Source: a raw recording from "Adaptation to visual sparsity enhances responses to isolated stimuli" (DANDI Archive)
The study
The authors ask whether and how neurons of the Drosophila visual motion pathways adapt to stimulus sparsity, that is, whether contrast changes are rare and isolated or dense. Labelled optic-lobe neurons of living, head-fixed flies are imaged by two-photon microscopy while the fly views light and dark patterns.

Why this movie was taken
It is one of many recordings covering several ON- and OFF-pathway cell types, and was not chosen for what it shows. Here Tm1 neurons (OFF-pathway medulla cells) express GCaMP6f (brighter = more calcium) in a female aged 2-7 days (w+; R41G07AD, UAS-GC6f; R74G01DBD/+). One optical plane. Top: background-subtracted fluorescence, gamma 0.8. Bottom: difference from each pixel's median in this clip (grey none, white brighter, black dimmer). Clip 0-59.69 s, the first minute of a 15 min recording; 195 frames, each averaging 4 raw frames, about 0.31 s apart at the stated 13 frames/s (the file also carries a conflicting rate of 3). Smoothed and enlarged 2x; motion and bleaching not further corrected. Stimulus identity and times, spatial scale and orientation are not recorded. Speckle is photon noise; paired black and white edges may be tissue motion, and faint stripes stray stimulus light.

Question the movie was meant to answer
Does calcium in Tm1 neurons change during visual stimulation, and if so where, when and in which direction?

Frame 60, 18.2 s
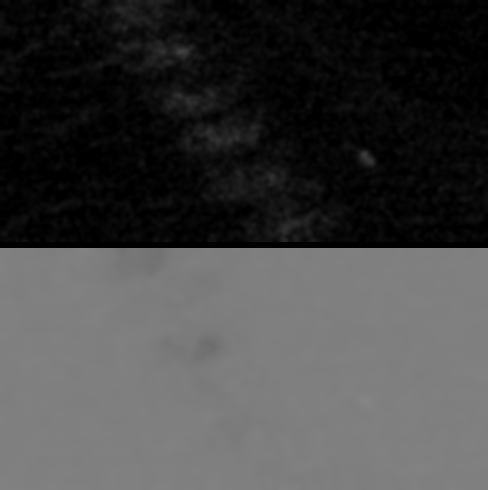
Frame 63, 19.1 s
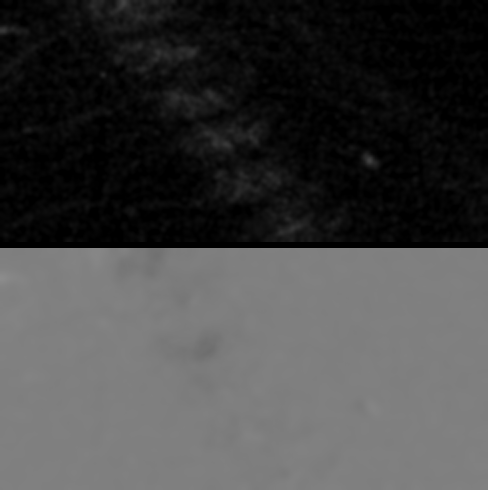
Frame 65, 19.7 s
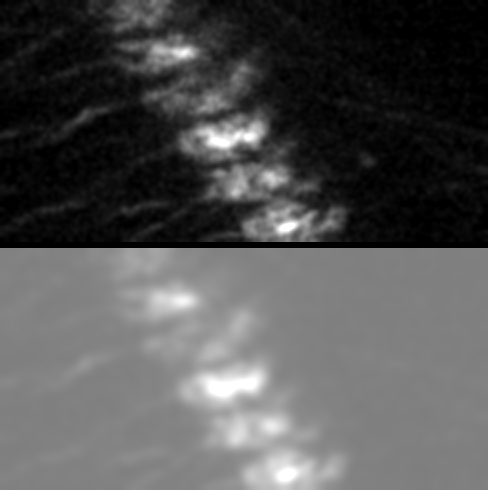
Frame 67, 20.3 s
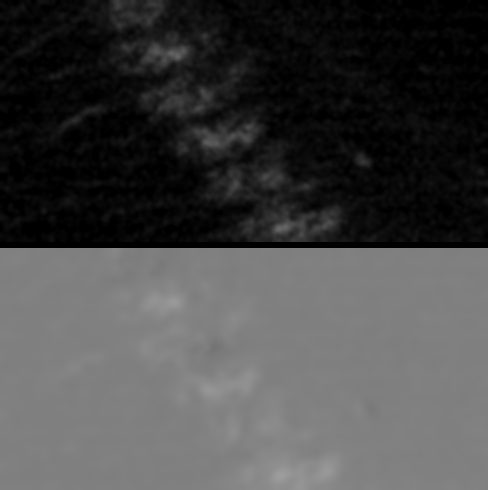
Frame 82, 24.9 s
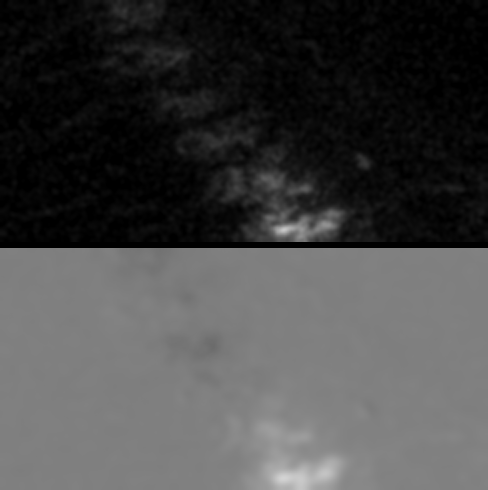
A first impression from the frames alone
Four-part response sequence that recurs after about 80 frames (24.6 s). The noted event onsets pair up at a constant lag: weak upward event starting on the far side of the sixth patch (12.9 and 37.5 s), strong downward wave (19.4 and 44.0 s; its first sign, a far-out fibre, at 19.1 and 43.7 s), upward wave (24.9 and 49.5 s), and a weak event marked by the fibre leading to the third patch (31.7 and 56.3 s). Each lag is about 24.6 s, and type and direction broadly match as well as timing. This goes beyond the roughly six-second rhythm in the summary. Inference: a repeating stimulus of about four items, perhaps motion in several directions, with two travelling along the row. If so, two trials of each item sit in this clip without stimulus logs. The first 10 s fits less clearly, only two cycles are seen, and intrinsic rhythm is not excluded.

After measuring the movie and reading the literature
A four-item moving test pattern, shown twice
The four-part sequence of calcium responses repeats after about 24.5 seconds, and a second fly with a different cell type shows the same timing with the opposite strong and weak events, so it is most likely a repeating test display of light and dark moving shapes and not a rhythm made by the brain.

What could not be tested comes first. There is no stimulus log, only one minute, two cycles and one fly for each cell type on this protocol. That the cycle comes from outside is therefore inferred, by comparing flies.

Tm1 cells respond mainly to darkening at one point in space, so a shape sliding across the eye lights a row of Tm1 columns in order. The first reader saw four events recur after about 24.6 s. Measured column by column, 4 of 4 items recur in time (lags 23.97-24.49 s): a weak upward sweep, a strong downward one, a strong upward one and a weak top-biased one. In 3 of 4 the direction recurs as well; the last cannot be read from Tm1. Among all lags, 79-80 frames stands alone.

The best test is a different fly. The Tm3 movie (ON pathway) covers the same first minute of a recording with the same raw-frame count. It shows the same lag and the same clock times, but its strong events are those that are weak in Tm1. Its five light-labelled events alternate in direction, 3 of 3 one way and 2 of 2 the other. An intrinsic rhythm would not be expected to match in clock time across two animals and to reverse in strength with cell type. Four movies with other lengths or windows lack the lag.

Several measurements limit this. Only 1 of 4 dark-labelled Tm3 events has a resolved direction. The rank correlation of amplitudes misses significance (p=0.058). The strong/weak split reaches p=0.014 in each movie, but a control Tm1 movie also reaches it, so that split proves little alone. In direction A each cell type's non-preferred events come about 0.3 s, one frame, late, as bars with a trailing edge would give, so 'edges' is less sure than 'light and dark, two directions'.

Could processing make this? Averaging four frames blurs onsets to 0.31 s but cannot create a 24.5 s lag, and identical processing does not in four other movies. Excluding saturated pixels changes nothing. The excerpt does limit the claim to two cycles.

In Tm1 the rises at 4.5 and 42 s, and sustained activity until about 54 s, lie outside the cycle.

The nearest paper opened, PMC13211874, says that its T4/T5 recordings always began with ON and OFF edges in four directions to choose cells. The present result is thus probably a decoded protocol. Weak Tm1 responses at light items differ from PMC8371135, which saw none to ON bars, but the source abstract already reports responses to both polarities.

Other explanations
1. Intrinsic rhythm. For: 2 unpaired Tm1 rises show activity not locked to the cycle. Against: another fly and cell type share lag and clock times with reversed strength. 0.02.

2. Motion, focus, averaging or splicing artefact. Against: column-by-column sweeps in alternating directions, background ROI 7-45 units against column peaks above 1000, same processing in 4 movies without the lag, lag unchanged without saturated pixels. 0.01.

3. Stray stimulus light. Against: signal follows labelled columns and fibres and differs in strength between Tm1 and Tm3. Below 0.01.

4. Repeating stimulus of another form, such as moving bars, gratings or polarity-mixed edges. For: in both movies the non-preferred polarity comes about 0.3 s late relative to equal spacing in direction A (Tm1 dark-to-light 12.57 and 12.37 s, light-to-dark 11.88 s; Tm3 11.93 and 11.84 s, light-to-dark 12.47 s), as a trailing opposite edge of a bar would give. This is about one frame (0.31 s), and a slower crossed-polarity response or unequal items would also do it; Tm3 direction B is not clean. 0.17 against the four-item form as stated; a light/dark bar version counts within the four-item form.

5. Chance pairing. For: only two cycles; a control movie passes two of the weaker tests. Against: lag peak in 2 of 2 movies of this protocol and 0 of 4 others. 0.02.

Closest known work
Nearest opened: PMC13211874 (passages). Same: Drosophila optic-lobe imaging where T4/T5 recordings 'always started by showing ON and OFF edges moving into four directions' for ROI selection. Differs: other study, T4/T5, four directions, 20 deg/s, later stimuli pseudo-randomised.

PMC8371135 (passages). Same: GCaMP6f in Tm1, positive responses to dark bars. Differs: it says Tm1 'did not respond to ON bars' (axon terminals); here Tm1 has weak positive events when Tm3 responds most. With no stimulus log this is a lead, not a contradiction.

PMC5582866 and PMC6917495: openings in search results only, not opened; background on ON/OFF direction tuning.

What is left as new: only the decoding of this unlogged recording (lag, item order, polarity guess). No new biology.

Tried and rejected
- Mean-trace Tm1-Tm3 cross-correlation: modest (r=0.18, rank 8 of 194; after 12 s 0.33, rank 4 of 155).
- 4.5 s rise as part of the cycle: no partner at 29.1 s in either movie; Tm3 also rises near 4.2 s almost everywhere at once, perhaps a display change (inferred).
- 42 s rise as part of the cycle: absent at 17.4 s and in Tm3.
- Light/dark amplitude split as stand-alone proof: rejected, since control Tm1 704 also passes.
- Equal item spacing within a direction: not exact; gaps alternate between about 11.9 and 12.5 s.
- Lag test in Tm1 870, Tm1 704, T4/T5 and L5: negative in 4 of 4. These control the method, not the biology, as protocols or windows differ.
- Saturation: dropping the 1.4% of pixels that reach 250 leaves the lag unchanged (r=0.45, 0.30).

